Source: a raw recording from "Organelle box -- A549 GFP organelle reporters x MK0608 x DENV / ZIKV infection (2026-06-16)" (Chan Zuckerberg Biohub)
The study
Live A549 human lung adenocarcinoma cells carrying one GFP organelle marker and one mCherry virus reporter are filmed with or without dengue or Zika virus, and with the antiviral MK-0608 (blocks viral genome replication) or its solvent DMSO.

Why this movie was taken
It is one field of many in a systematic comparison, not chosen for its content. This is well C2: dengue virus with DMSO; companion movies show uninfected and MK-0608 wells. Top left: GFP-TOMM20 (mitochondrial outer membrane). Top right: label-free phase, one plane. Bottom left: mCherry pAL40, a dengue infection sensor; from general knowledge, not the record, such sensors are anchored in the endoplasmic reticulum and designed to enter the nucleus when cut by the viral protease. Bottom right: merge, GFP green, mCherry magenta. Spinning-disk confocal, 0.353 µm per pixel. Only four frames, 0, 6, 12 and 18 h after the first; filming began a few hours after virus was added, dose not given. Cells can move, divide or detach unseen between frames. GFP is a maximum projection that may miss part of the cell depth. Contrast is fixed, gamma 0.7, and bright parts can saturate; bleaching, drift and focus are uncorrected.

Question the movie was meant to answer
Do the sensor's distribution, the mitochondria and the cells change over 18 h in the dengue-infected, vehicle-treated well, and if so how?

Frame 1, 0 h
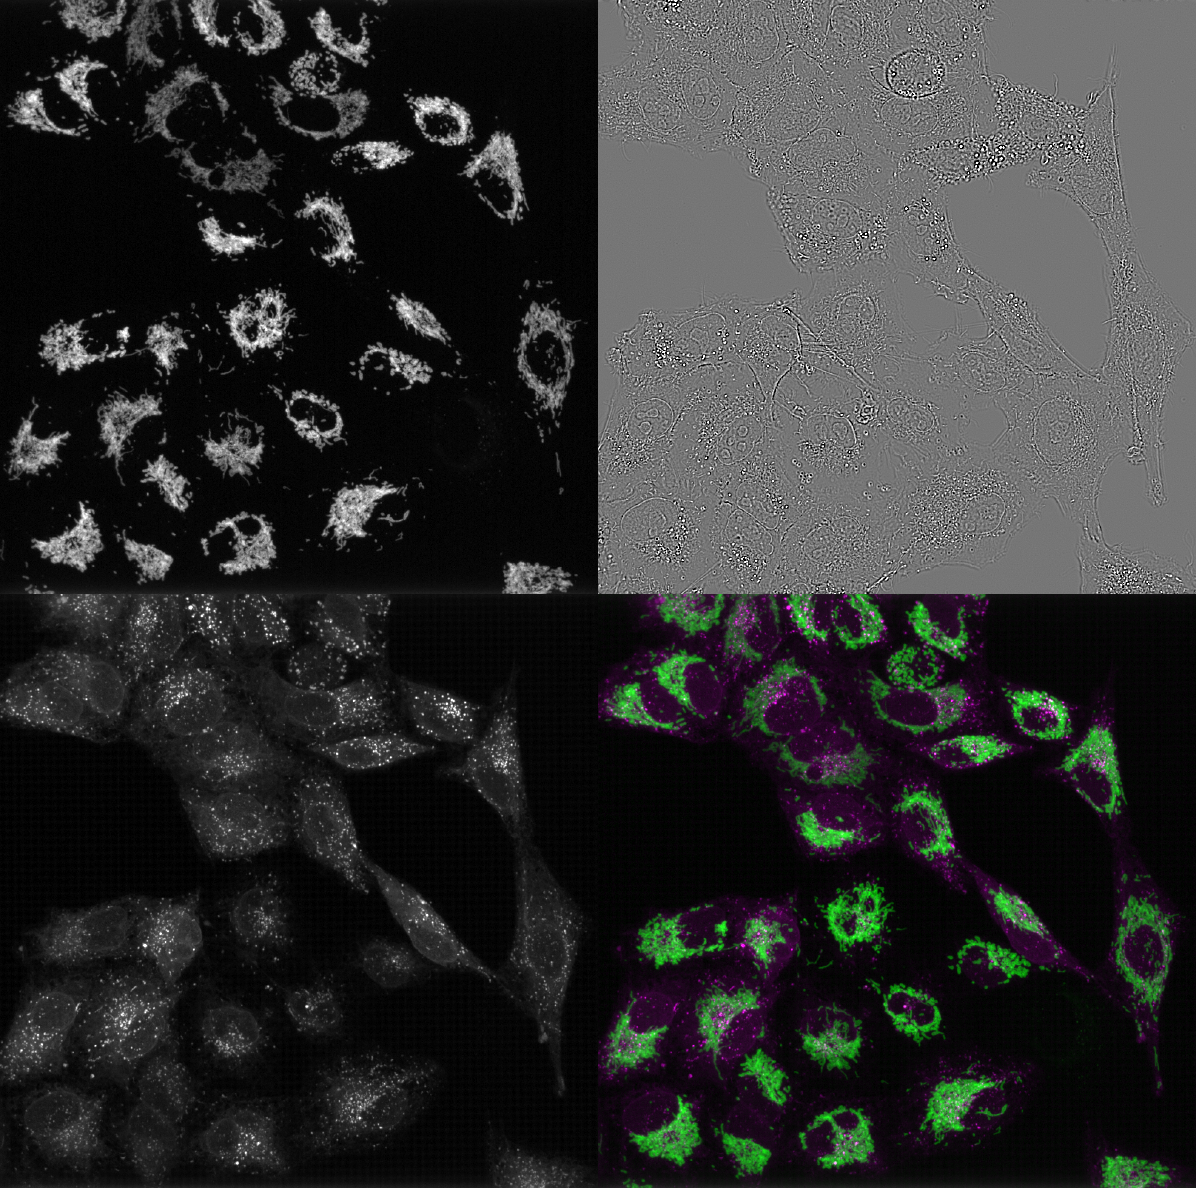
These A549 lung epithelial cells are at an early stage of a possible dengue infection, and none clearly shows the sensor concentrated in its nucleus. Dengue enters by endocytosis, and its RNA is translated at the endoplasmic reticulum into a polyprotein that the viral NS2B-3 protease helps cut. The pAL40 sensor probably exploits that protease: intact, it should stay on ER membranes, and once cut, its mCherry should move into the nucleus. DMSO leaves replication unblocked, so this well asks whether that switch occurs and what happens to the mitochondria and cells.

For now, mCherry is a dim cytoplasmic haze with many bright puncta, often beside the nucleus. Many nuclei are no brighter than their surroundings; in a few cells, such as the slender one bridging the gap, nuclear and cytoplasmic signal are hard to separate. The puncta may be sensor in lysosomes or aggregates, and do not by themselves indicate infection.

TOMM20 outlines dense, mostly tubular mitochondria gathered around or to one side of nuclei, and expression varies, with one spread cell almost unlabelled. Most cells are flat and attached. One round, phase-distinct cell has short, scattered mitochondria, consistent with mitosis, though early detachment is possible. Infection is therefore not yet evident, but not excluded.

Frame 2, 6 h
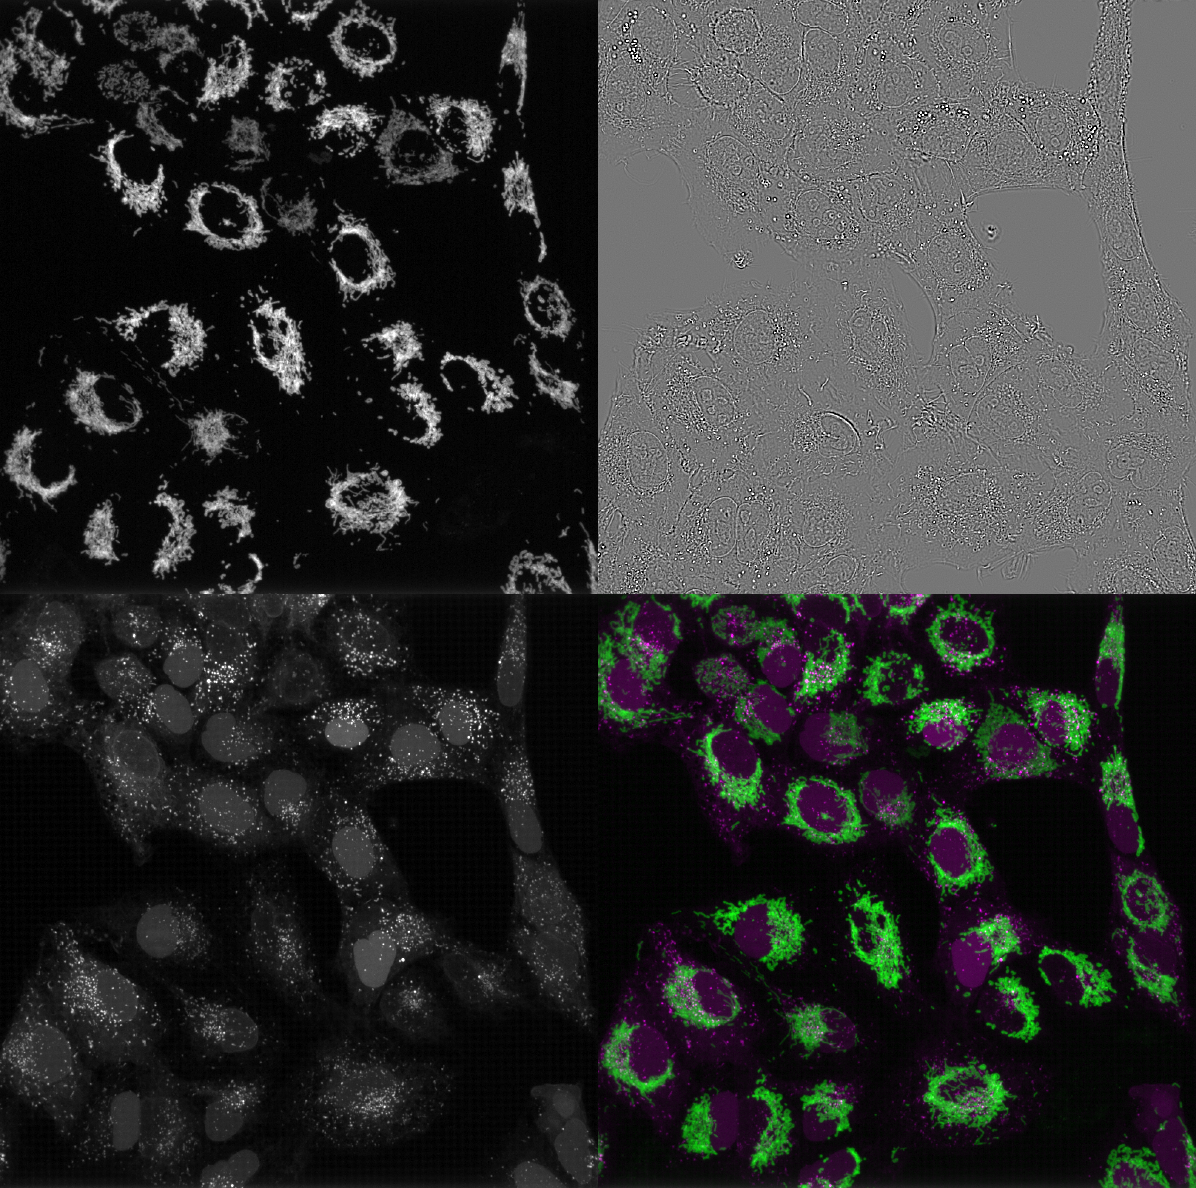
Over these six hours, many cells moved the sensor's mCherry into their nuclei, as expected if dengue protease is now cutting it from ER membranes. Many nuclei are now smooth, filled ovals brighter than the surrounding cytoplasm, whereas at 0 h few stood out. Companion fields support a viral cause: at this time uninfected cells keep sensor outside their nuclei, and MK-0608-treated infected cells show almost no filled nuclei, so the switch needs virus and comes sooner when replication is unblocked.

The response is uneven: the brightest nucleus borders the gap, while the elongated central cell and the large spread cell below remain cytoplasmic and punctate, probably because they were infected later, less heavily or not at all. A nearly unlabelled cell cannot report either way. Puncta persist in switched cells, so that pool is probably not readily released.

TOMM20 still shows mostly tubular mitochondria in crescents or rings around the nuclei, as at 0 h and as in uninfected cells, so this arrangement is no sign of infection. Two neighbouring rounded cells have short, scattered mitochondria and diffuse mCherry, probably in or just after mitosis. Most other cells remain flat and attached, so sensor activation precedes any widespread mitochondrial fragmentation or cell loss here.

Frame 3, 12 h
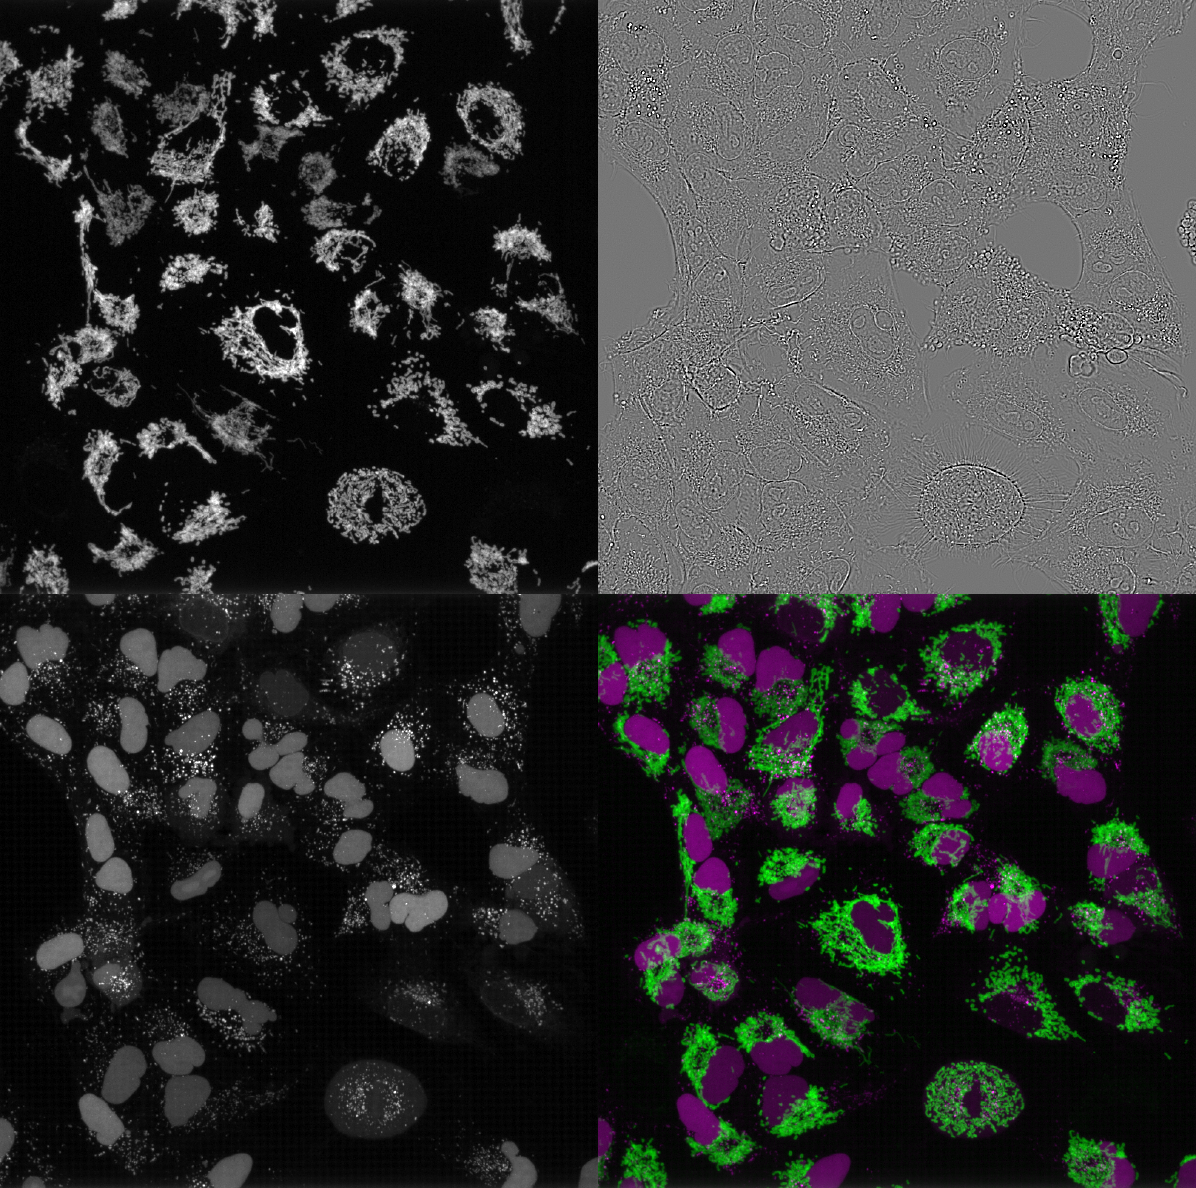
Infected cells have probably kept cutting sensor: mCherry in clearly filled nuclei is about twice as bright as at 6 h, while the cytoplasmic haze has faded. That favours relocation over higher expression alone, since uninfected companion cells make more sensor over the same hours but keep it in the cytoplasm. Cytoplasmic puncta remain but are somewhat weaker relative to the mitochondrial signal. A minority lag, including two spread cells with dark nuclei. A large central cell has a dim nucleus but almost no cytoplasmic haze, so it has probably cut its sensor and simply carries little.

Many bright nuclei are now indented, kidney-shaped or lobed, and TOMM20-labelled mitochondria often lie in the hollow. Flaviviruses gather remodelled ER into a replication compartment beside the nucleus (shown for Zika virus, PMC10754076), so such a mass may be pressing on it here; these markers cannot show it, and crowding or abnormal division could contribute. Occasional lobed nuclei and one-sided mitochondria also occur in uninfected cells. The two dark-nucleus cells have shorter, scattered mitochondria, so mitochondrial shape does not simply follow sensor activation.

One rounded cell with retraction fibres and a mitochondria-free central slit is probably in metaphase. Its mCherry fills even the slit, whereas a comparable unswitched mitotic cell in an MK-0608 field excludes sensor there, so it probably holds soluble, already-cut sensor. Phase shows blebs and a rounded cell at the edge, suggesting local damage, but most cells remain attached.

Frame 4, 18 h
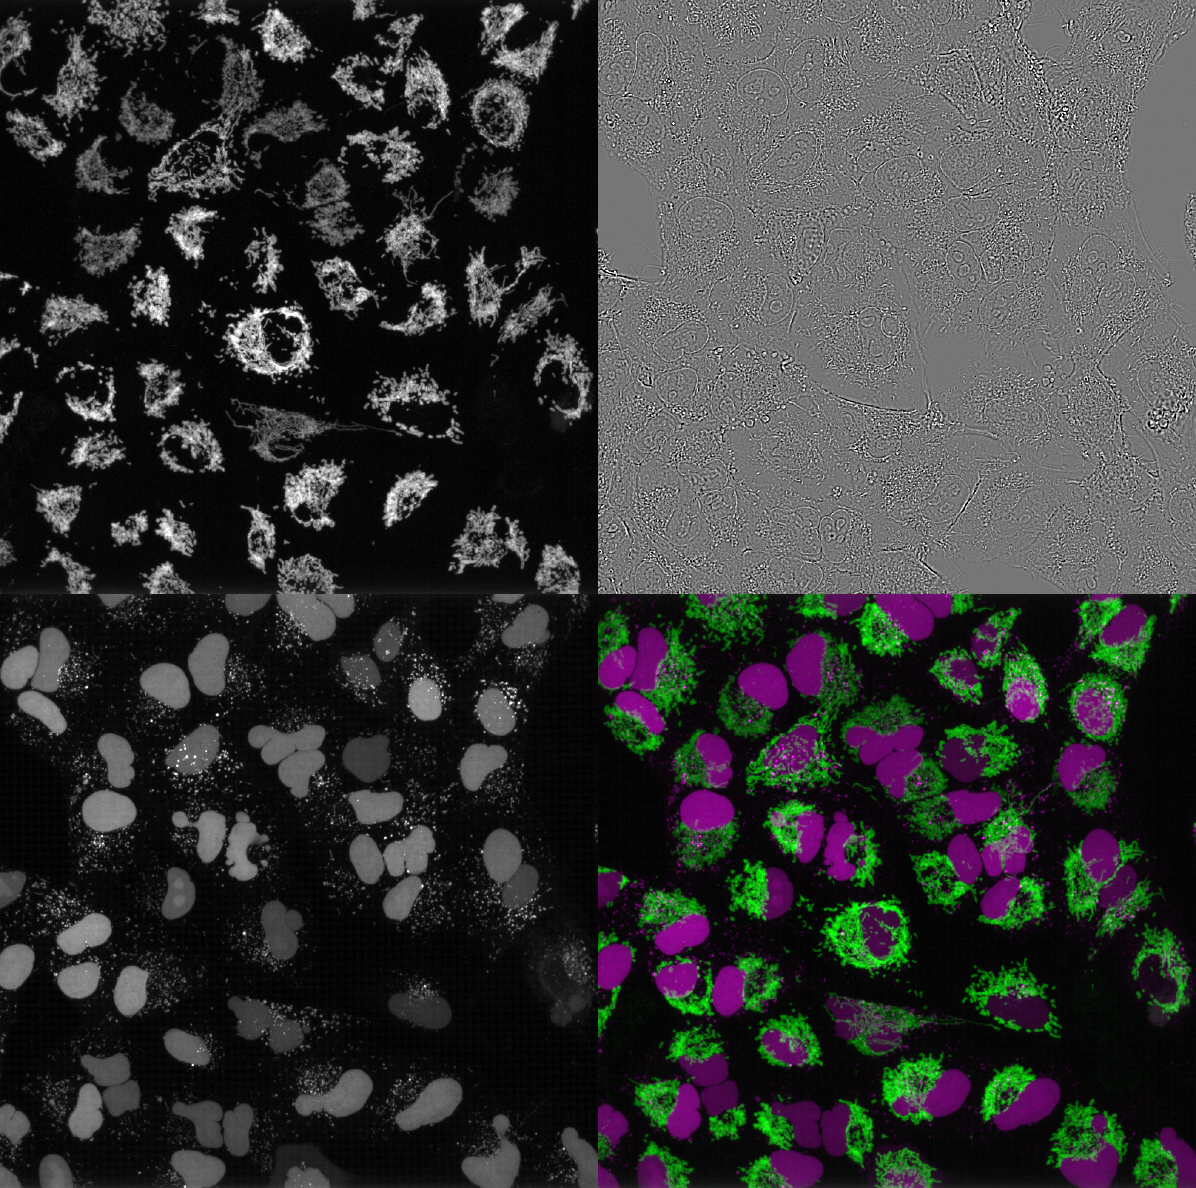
Infection has probably spread to, or matured in, some of the lagging cells: one of the two spread cells with dark nuclei at 12 h now has a dim but filled nucleus, about twice as bright as before and brighter than its cytoplasm, suggesting late sensor cutting. At least one cell at the edge still has a dark nucleus. Nuclei that were already bright gained only about a fifth, far less than the doubling before 12 h. Their cytoplasm holds almost no haze, so most available sensor may already be cut, leaving new synthesis to limit further gain; a balance with loss is also possible.

Puncta are weaker again relative to mitochondrial signal, about 40% below 0 h, whereas they held steady in an uninfected field. That pool is therefore slowly lost or no longer refilled.

Nuclear deformation persists and is extreme in places, with one nucleus curved and knobbly around packed mitochondria. This still fits pressure from a perinuclear mass, but nuclear damage or faulty nuclear reassembly after mitosis is possible. The newly switched cell keeps the short mitochondria it had beforehand, while others retain long tubules, so sensor entry brings no uniform fragmentation.

The mitotic cell is gone; two flat cells with bright nuclei flank its former site and may be its daughters, though the gap hides division. Phase shows a granular clump at the edge, probably dying cells, but most remain attached and the field is fuller than at 0 h.

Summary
Dengue RNA is translated at the ER, where the viral protease helps cut the polyprotein. The sensor is thought to exploit that protease, with cutting freeing mCherry to enter the nucleus; in a similar published sensor, nuclear entry began about 8 h after infection (PMC9640912). At 0 h these A549 cells held sensor as cytoplasmic haze and puncta, and none showed clear nuclear concentration. By 6 h many nuclei had filled. By 12 h most were bright, filled nuclei had about doubled in brightness and the haze had faded, consistent with viral protease accumulating. By 18 h the bright nuclei had gained only about a fifth, while one lagging cell had switched dimly, through slower or later infection.

Many nuclei became indented or lobed at 12 and 18 h, with mitochondria often in the hollows, perhaps displaced by remodelled perinuclear membranes. TOMM20 showed no uniform fragmentation; tubular networks persisted in many cells. One cell was probably in metaphase at 12 h. Blebs and a granular clump suggest a few dying cells, but most stayed attached to 18 h.

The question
Sensor distribution changes clearly: mCherry moves from cytoplasm to nucleus between 0 and 6 h, strengthens by 12 h, then nearly levels off by 18 h, unevenly between cells. Another field of this well switches too. Uninfected fields do not switch convincingly by 18 h, although their total mCherry rises similarly, and MK-0608 fields switch mainly at 12 to 18 h. The switch is therefore virus-dependent, and the antiviral appears to delay rather than abolish it, in the one well compared.

Mitochondria show no clear infection-specific change: crescents, rings and one-sided clusters are present at 0 h and in uninfected cells, and the length of separable mitochondria stays near 2.6 to 2.8 µm. Other work in A549 cells found impaired mitochondrial fusion in dengue infection (PMC4696832), which these still frames cannot test. Nuclei deform, far more often than in uninfected fields. There is no widespread cell loss and the field fills, although detached cells could go unseen and six-hour gaps prevent reliable tracking.

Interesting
1. Lobed nuclei include some with weak mCherry, such as the large central cell at 12 and 18 h. Its cytoplasm is nearly empty of haze, so it has probably cut a small supply of sensor; brightness is a poor measure of protease activity. Late-switching MK-0608 cells also have lobed nuclei, so deformation may follow infection, but the cause is uncertain. Staining lamin, ER and double-stranded RNA would test for pressure from replication membranes, and frequent imaging would test for faulty nuclear reassembly after mitosis.

2. Puncta outlast the haze but weaken by about 40% relative to mitochondrial signal, while holding steady in an uninfected field. They may be sensor in lysosomes or aggregates, out of the protease's reach and no longer refilled once new sensor is cut. The decline is measured; identity is a guess. LAMP1 staining and a cleavage-resistant sensor would help.

3. The probable metaphase cell contains mCherry even in its mitochondria-free centre, where an unswitched mitotic cell excludes it, and two flat cells with bright nuclei flank its former site at 18 h. Already-cut sensor could disperse when the nuclear envelope opens, so infected cells may still divide. Confidence is moderate at best, since few cells were compared and division was not seen. Imaging every 10 minutes with a DNA marker, then staining for viral NS3, would test this.

